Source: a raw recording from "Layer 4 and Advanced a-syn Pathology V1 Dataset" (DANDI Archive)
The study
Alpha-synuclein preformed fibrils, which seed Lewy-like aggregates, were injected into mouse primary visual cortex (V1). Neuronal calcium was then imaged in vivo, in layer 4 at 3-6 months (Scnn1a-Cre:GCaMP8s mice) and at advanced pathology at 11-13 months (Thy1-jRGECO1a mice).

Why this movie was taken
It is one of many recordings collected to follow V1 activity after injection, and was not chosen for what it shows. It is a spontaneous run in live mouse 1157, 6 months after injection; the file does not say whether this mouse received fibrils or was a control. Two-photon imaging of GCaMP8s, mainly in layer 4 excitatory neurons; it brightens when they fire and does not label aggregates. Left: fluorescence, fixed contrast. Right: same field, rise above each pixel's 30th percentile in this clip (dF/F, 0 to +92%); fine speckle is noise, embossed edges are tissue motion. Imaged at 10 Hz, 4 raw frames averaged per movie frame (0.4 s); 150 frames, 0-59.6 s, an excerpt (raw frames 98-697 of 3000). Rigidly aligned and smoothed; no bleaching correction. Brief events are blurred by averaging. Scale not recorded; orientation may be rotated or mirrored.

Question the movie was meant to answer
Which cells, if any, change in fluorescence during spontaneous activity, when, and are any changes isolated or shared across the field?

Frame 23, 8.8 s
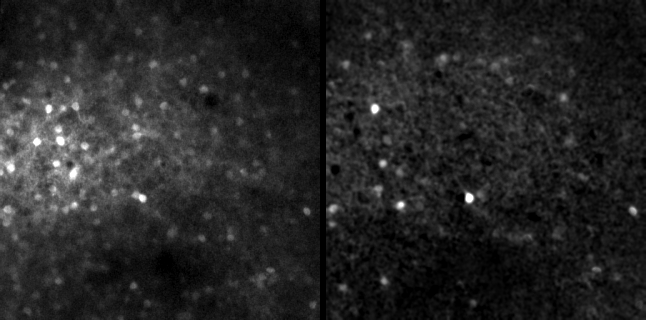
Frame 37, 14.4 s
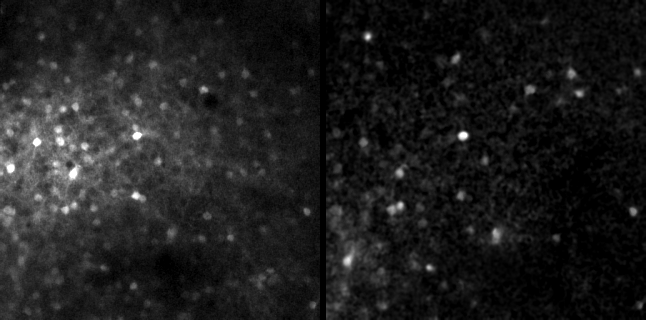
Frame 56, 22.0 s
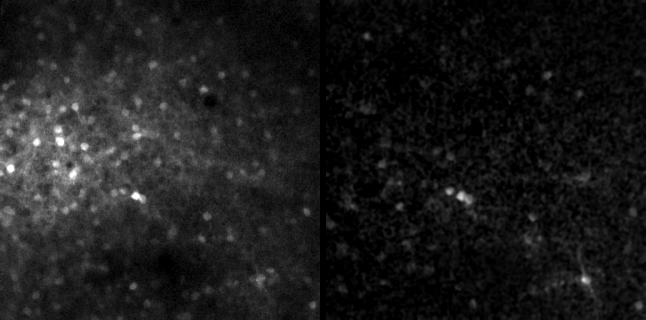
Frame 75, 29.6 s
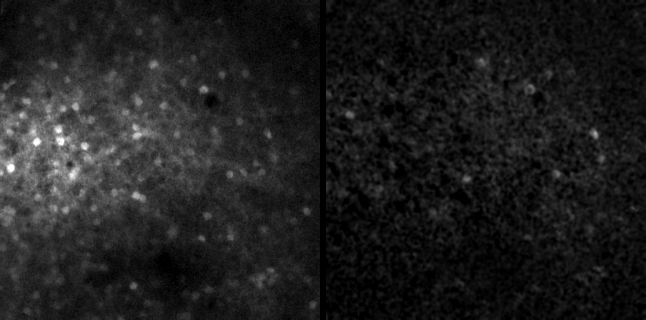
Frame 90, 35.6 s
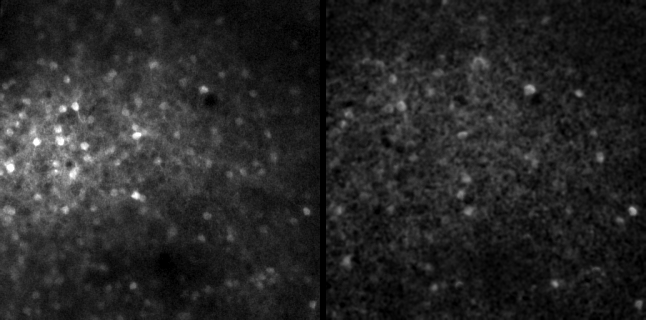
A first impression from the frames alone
Neighbours take turns, and one member becomes a dark hole while another is active. Seen: the outer cell leads at 4.4-10 s, both touching cells show at 11.6 s, the middle cell leads at 20.4 s, the outer cell again by 23.6 s and at 45.2 s. At 37.2-38.8 s the middle cell is raised at first while a round cell-sized hole lies where the outer cell had been. At 54.4, 56.0 and 59.6 s the third cell is raised while the hole lies at about the middle cell's position. The notes describe unequal timing and put the late dark edge down to motion, but a hole that recurs and moves to a different member needs more than a single shift. Inference: these cells may compete through shared interneurons, or may simply have different inputs. A simpler cause is that cells active for much of the clip have a raised 30th-percentile baseline, so rest looks negative. Motion also makes bright/dark pairs.

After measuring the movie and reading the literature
Neurons' dark holes are mostly a display effect
In one pair of touching brain cells, brightness really did swap early in a one-minute clip, but the dark holes appear only in the baseline-subtracted picture (in none of 43 hole cases was the cell darker than its surroundings in raw light), and the swapping did not continue as a rule.

What came out against a simple reading comes first. The tests that would settle competition, the full 3000 raw frames at 10 Hz or a perturbation, could not be run. The same pair could not be found in this mouse's other two movies. And lowering the display baseline does not erase every hole.

Three bright cell bodies lie near the lower edge of the dense region, but only the middle and outer touch. Their early exchange is real: in unmixed raw fluorescence the outer cell rises as the middle falls, and by frame 28 they have swapped back. Light bleed would make them more alike, so does not explain it.

The exchange is not a lasting rule. Both cells are active together later, with 16 shared frames where 19 are expected. Their correlation, -0.34, becomes +0.24 without the first 30 frames, and stays negative if any other block is removed. In five other movies, 7 of 101 near pairs were as strongly opposed, no clear excess over distant pairs.

The holes are display contrasts: in 0 of 43 hole cases (21 middle, 22 outer) is the cell darker than its surround in raw fluorescence. The right panel subtracts each pixel's 30th percentile in the clip. The middle cell is active for most of it, so its reference (726) exceeds its low level (543). In frames 94-98 the outer cell is close to its own reference while the surround is 12-17% up. With a lower baseline and brightness correction together, the cell stays below its surround in 7 of 21 and 18 of 22 cases, by more than 0.1 in only 3 and 5.

Against this reading, holes tend to fall when the other cell is active (p=0.068 for each), these cells have more holes than nearly all others, and baseline inflation did not predict holes across cells. Small shifts are larger in the outer cell's hole frames (p=0.008), so motion may contribute; focus drift was not settled.

Processing therefore matters: the percentile baseline makes the holes, the 60 s excerpt makes that baseline unrepresentative and leaves one exchange to carry the correlation, and averaging four frames hides spike timing. Clipping flattens the peaks. It would not create the exchange.

Seen: one exchange in one pair. Untested: its cause, including shared interneurons or behavioural state. That baseline choice can create negatives is known (PMC8032960), so nothing of principle is new. The record reports no such result, and the mouse's treatment is unknown, so nothing here bears on disease.

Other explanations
1. Competition through shared interneurons (about 5%). For: exchange in frames 8-30; holes tending to coincide with the other's activity (p=0.068). Against: joint activity later, r=+0.24 after frame 30, no clear near-pair excess in five other movies. Needs the full 3000 frames or a perturbation; neither was available.
2. Opposed or different shared inputs, such as behavioural state, behind the early swap (about 15-20%, compatible with the best explanation). No behaviour record in the file; untested.
3. Tissue motion. Main cause unlikely (about 5%): shifts at most 0.5-0.6 px, two cells stay separate and in place. It may contribute: the outer cell's hole frames have larger shifts (p=0.008) and the middle cell's a slightly lower focus proxy (p=0.04). These p values are uncorrected.
4. Light bleed between touching cells: makes traces more alike, so it does not create the exchange; the exchange persists after unmixing.
5. True suppression below rest (under 5%). Outer in hole frames averages 255, 5th percentile 247, minimum 198; middle averages 602, 5th percentile 457, minimum 395. So both sit at or above their own low level on average. Resting level itself is unknown in a 60 s clip.

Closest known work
Nearest: PMC8032960 (passages opened): choice of F0 changes the interpretation of calcium data, and one F0 method gave negative amplitudes. Same: baseline choice makes apparent negatives. Differs: it suggests bleaching; here long activity plus field-wide brightness. Nothing of principle is left as new.
PMC8643497 (passages opened): striatal alpha-synuclein fibril seeding, two-photon GCaMP6s in S1, pairwise correlations against circular shifts; unchanged when stationary, raised during whisking. Same: method and disease model. Differs: no alternation of touching cells in the passages read.
PMC7604497 (passages opened): models feature-specific suppression between excitatory cells of mouse visual cortex. Same: the competition idea. Differs: causal perturbation, and tuning, absent here.
PMC4725109 (passages opened): cat V1 pairwise correlations mostly positive, weak negative tail. Same: some negative pairs are ordinary. Differs: species, electrodes.
PMC5823956 (abstract opening only): neuropil and neighbour contamination of ROI signals.

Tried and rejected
- Neuropil-corrected correlations: middle/outer -0.14 (p=0.26), detrended -0.34 (p=0.08); third/middle -0.43 (p=0.045), detrended -0.21 (p=0.23).
- Unmixed third/middle -0.38 (p=0.008, global removed) falls to -0.17 (p=0.25) after detrending. Their low co-activity (11 against 24.5 frames, no shift lower-or-equal) rests mainly on one late episode of the third cell, frames 122-150, as the middle declines.
- Hole frequency from baseline inflation across cells: failed (Spearman -0.17).
- Low baseline alone or brightness correction alone: neither removes the outer cell's holes; together they leave mostly small residues.
- Six frames first used for the hole test; extended to all 43 hole cases, which weakened the claim.
- Motion dismissed at first; a permutation by circular shift showed a difference for the outer cell.
- Injected control was strict alternation, so sensitivity to weak competition is unknown.
- The focus proxy was weak: a blurred control frame scored 0.970 within the observed range 0.919-0.973, so it does not establish focus stability.
- No p value is corrected for the several pairs and versions tested.

